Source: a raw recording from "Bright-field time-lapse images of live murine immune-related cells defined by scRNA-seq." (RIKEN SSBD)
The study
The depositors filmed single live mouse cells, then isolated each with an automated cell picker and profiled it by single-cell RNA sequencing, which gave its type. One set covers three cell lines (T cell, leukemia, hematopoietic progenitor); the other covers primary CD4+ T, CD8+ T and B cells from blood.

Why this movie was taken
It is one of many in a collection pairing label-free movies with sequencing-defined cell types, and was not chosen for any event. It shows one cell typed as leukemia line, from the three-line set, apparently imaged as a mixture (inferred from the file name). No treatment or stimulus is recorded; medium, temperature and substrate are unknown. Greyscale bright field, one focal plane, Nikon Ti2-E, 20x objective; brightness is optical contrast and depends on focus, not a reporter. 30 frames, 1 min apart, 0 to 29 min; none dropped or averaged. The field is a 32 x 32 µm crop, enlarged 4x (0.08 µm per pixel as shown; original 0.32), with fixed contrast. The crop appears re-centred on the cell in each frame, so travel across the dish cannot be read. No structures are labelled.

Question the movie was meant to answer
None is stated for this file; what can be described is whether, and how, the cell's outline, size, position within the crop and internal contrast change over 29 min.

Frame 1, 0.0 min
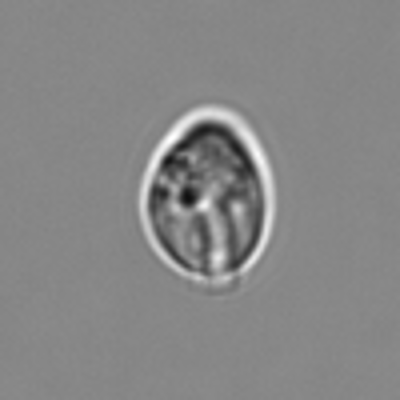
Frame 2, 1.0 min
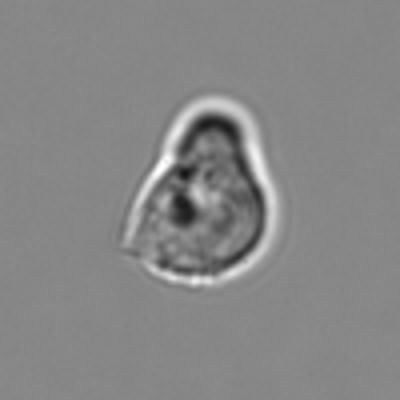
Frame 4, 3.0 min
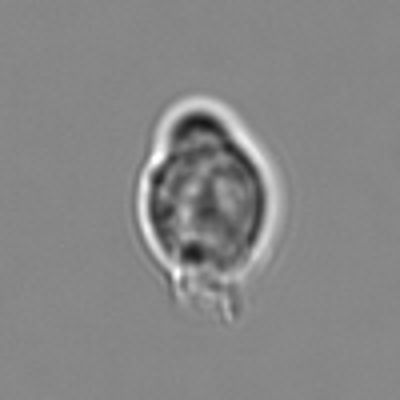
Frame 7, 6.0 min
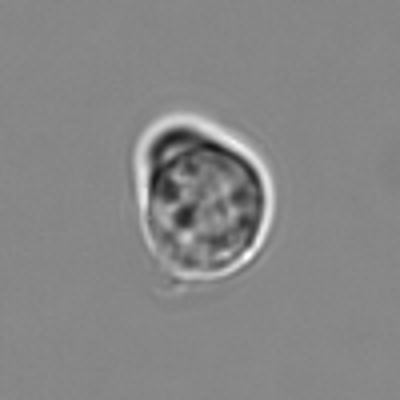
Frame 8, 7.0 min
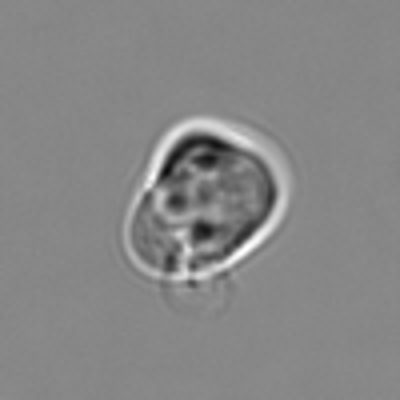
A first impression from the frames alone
Protrusive side has memory: three successive sectors rather than random restarts after 9 min. Seen: the protrusive sites group in time. From 0 to 10 min they lie mostly around the original broad pole, with excursions onto its flanks. From 11 to 15 min the rim, lobe, faint sheet and spike all fall on one adjoining side (right in the display, reaching its upper part). After the calm 16 to 19 min spell, the weak sector, spike, teardrop point, ruffled front, tag, weak border and final bulge (20, 21, 22, 23, 24, 26, 29 min) all fall on the other side, roughly opposite the second sector. The thick cap is usually roughly opposite the active sector. This revises my summary, which said later protrusions simply changed sides: overt elongation lasts only 1 to 3 min, but the preferred sector seems to last about 5 to 10 min, even across round frames (21, 25, 27 to 28 min). Inference: a hidden polarity cue (cortical myosin, centrosome, nucleus position or local adhesion) may outlive the visible shape and be reset during rounding. Sectors are broad and events few, so chance grouping and rolling remain possible.

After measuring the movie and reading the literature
Leukemia cell's bulges cluster on successive sides
In this mouse leukemia cell, thin bulges and spikes kept coming from one side for minutes before another side took over, and the two other protruding leukemia cells checked also favoured one side for minutes, but a hidden memory was not shown: the favoured side survived only 1 of 3 pauses, and the cell may have been turning.

What could not be tested comes first. Nothing in this movie marks myosin, the centrosome or adhesion, and the crop follows the cell without fixed marks, so neither a memory mechanism nor rolling can be settled. The one memory test available, whether the favoured side survives a pause, succeeded in 1 of 3 gaps of two or more unscored frames in two cells. The longest pause, 16-19 minutes here, ended with protrusions on the opposite side.

What is seen is solid. Thin sheets, spikes and lobes of this leukemia cell fall on three sides in turn. I shuffled and rotated the frames, scored the active side and restored the order. I had seen the movie, so scoring was only partly blind. Sites lie near 249 degrees for 0-10 minutes, 6 degrees for 11-15 minutes and 184 degrees for 20-29 minutes. Similarity exceeds shuffled order for lags of 1-4 minutes and fades by 5. A left-free three-part split breaks at 11 and 20 minutes (p = 0.001), although after 10 minutes alone the first break moves to 14 minutes. The result survives a scoring error of 25 degrees.

Grouping over minutes appears in 3 of 3 protruding leukemia cells scored: briefly in a second cell and for most of the movie in a third, whose ruffled front faces away from a lasting knob. Only this cell shows three sectors. Other cell types were not scored.

Halo strength needs care: a motionless round cell has the same fixed asymmetry. Spikes and lobes changing side cannot come from that bias, from averaging (none was done) or from re-centring, which does not rotate the image.

Rotation remains a live rival. The best-fitting turn of internal texture follows protrusion changes better than shuffled pairs in most overlapping settings, but single matches are mostly at chance, the largest jump is unmatched, the test largely fails in the second cell, and protrusions alter the texture. A granule seems to swing as the sector changes yet later stays away from the active side. Smooth drift explains the clustering but poorly the 161 degree one-minute jump.

The record does not discuss protrusion direction and no paper was found. The nearest opened work reports pseudopod memory of seconds to two minutes in Dictyostelium, with similar memory in neutrophils; five-minute runs separated by blebbing reorientation are known in zebrafish progenitors. What remains new is a description in this leukemia line. I read it as ordinary short-lived polarity, possibly mixed with turning. Fresh scorers, surface beads and faster film would separate the two.

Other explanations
1. Rotation or rolling carrying one body-fixed active site (about 40% as a substantial contributor; overlaps the main explanation). FOR: best-fit texture rotation follows protrusion-angle change beyond shuffling in 7 of 8 overlapping settings by mean cosine (p 0.018-0.057) and 5 of 8 by sine correlation (p 0.004-0.10). At 12-15 min texture turns +66, +48, +30 deg as sites shift +39, +41, +22. A dark granule is near 12 deg at 16 min and 263 deg at 17 min, if the same. AGAINST: most single-pair matches lie within chance for unrelated cells (median 0.23, 99% 0.38); protrusions alter the texture; the 161 deg jump is unmatched (+18 to -102 deg); summed rotation over 15-20 min varies from -120 to -429 deg with settings; the granule stays near 270-307 deg at 20-25 min while sites lie at 142-241. In 12_17 only 1 of 8 settings is significant by each measure. Control: an imposed 60 deg turn was recovered within 3 deg.
2. Smooth angular drift without sectors: about 20%; clustering fits, the 161 deg jump fits poorly.
3. Memory cue surviving rounding: about 7%; 1 of 3 gaps supports it.
4. Chance grouping or scorer expectation: about 5%; shuffling and added error reject chance, but one scorer had already seen the movie.
5. Optical halo bias: real, but cannot make spikes and lobes change side; under 5% as sole cause.

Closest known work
PMC7877599 (opened, passages read), the nearest: pseudopod positions are not random; in Dictyostelium about 20 s positional memory and about 2 min polarity-axis memory through rear myosin, with similar memory in neutrophils and mesenchymal stem cells. Same: protrusions recur on one side until a new axis forms. Differs: migrating polarized cells, second-scale sampling, mutants. Left as new: only its description in a mouse leukemia line in bright field, with sectors of about 5-10 min in this cell.
PMC7465517 (opened, passages read): review of the same memory.
PMC5010735 (opened, passages read): zebrafish progenitors alternate runs (mean 5 min) with blebbing tumbles (about 3 min) that turn the next run by 56-68 deg on average. Same: minutes-long phases with reorientation. Differs: in vivo migration tracks.
PMC4328143 (opened, passages read): stable-bleb polarity kept by cortical flow; differs in its invariant polarized shape.
PMC9337749, PMC5532237 (not opened; abstracts): bleb positioning at the leading edge and by cell geometry.

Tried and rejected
Outline protrusions beyond an opened body mask: noisy on round frames. Raw halo weakness as sole measure: fixed optical bias, and the static cell also gives significant autocorrelation. Automatic granule detection: switches between rim and granule before 15 min. Single-pair texture rotation: mostly at chance, so only its joint relation to protrusion angle was used. Memory inside the third sector of this cell and inside the long front sector of 9_11: none beyond constant direction. T cell 10_51 was shuffled for scoring but had no distinct site to score.

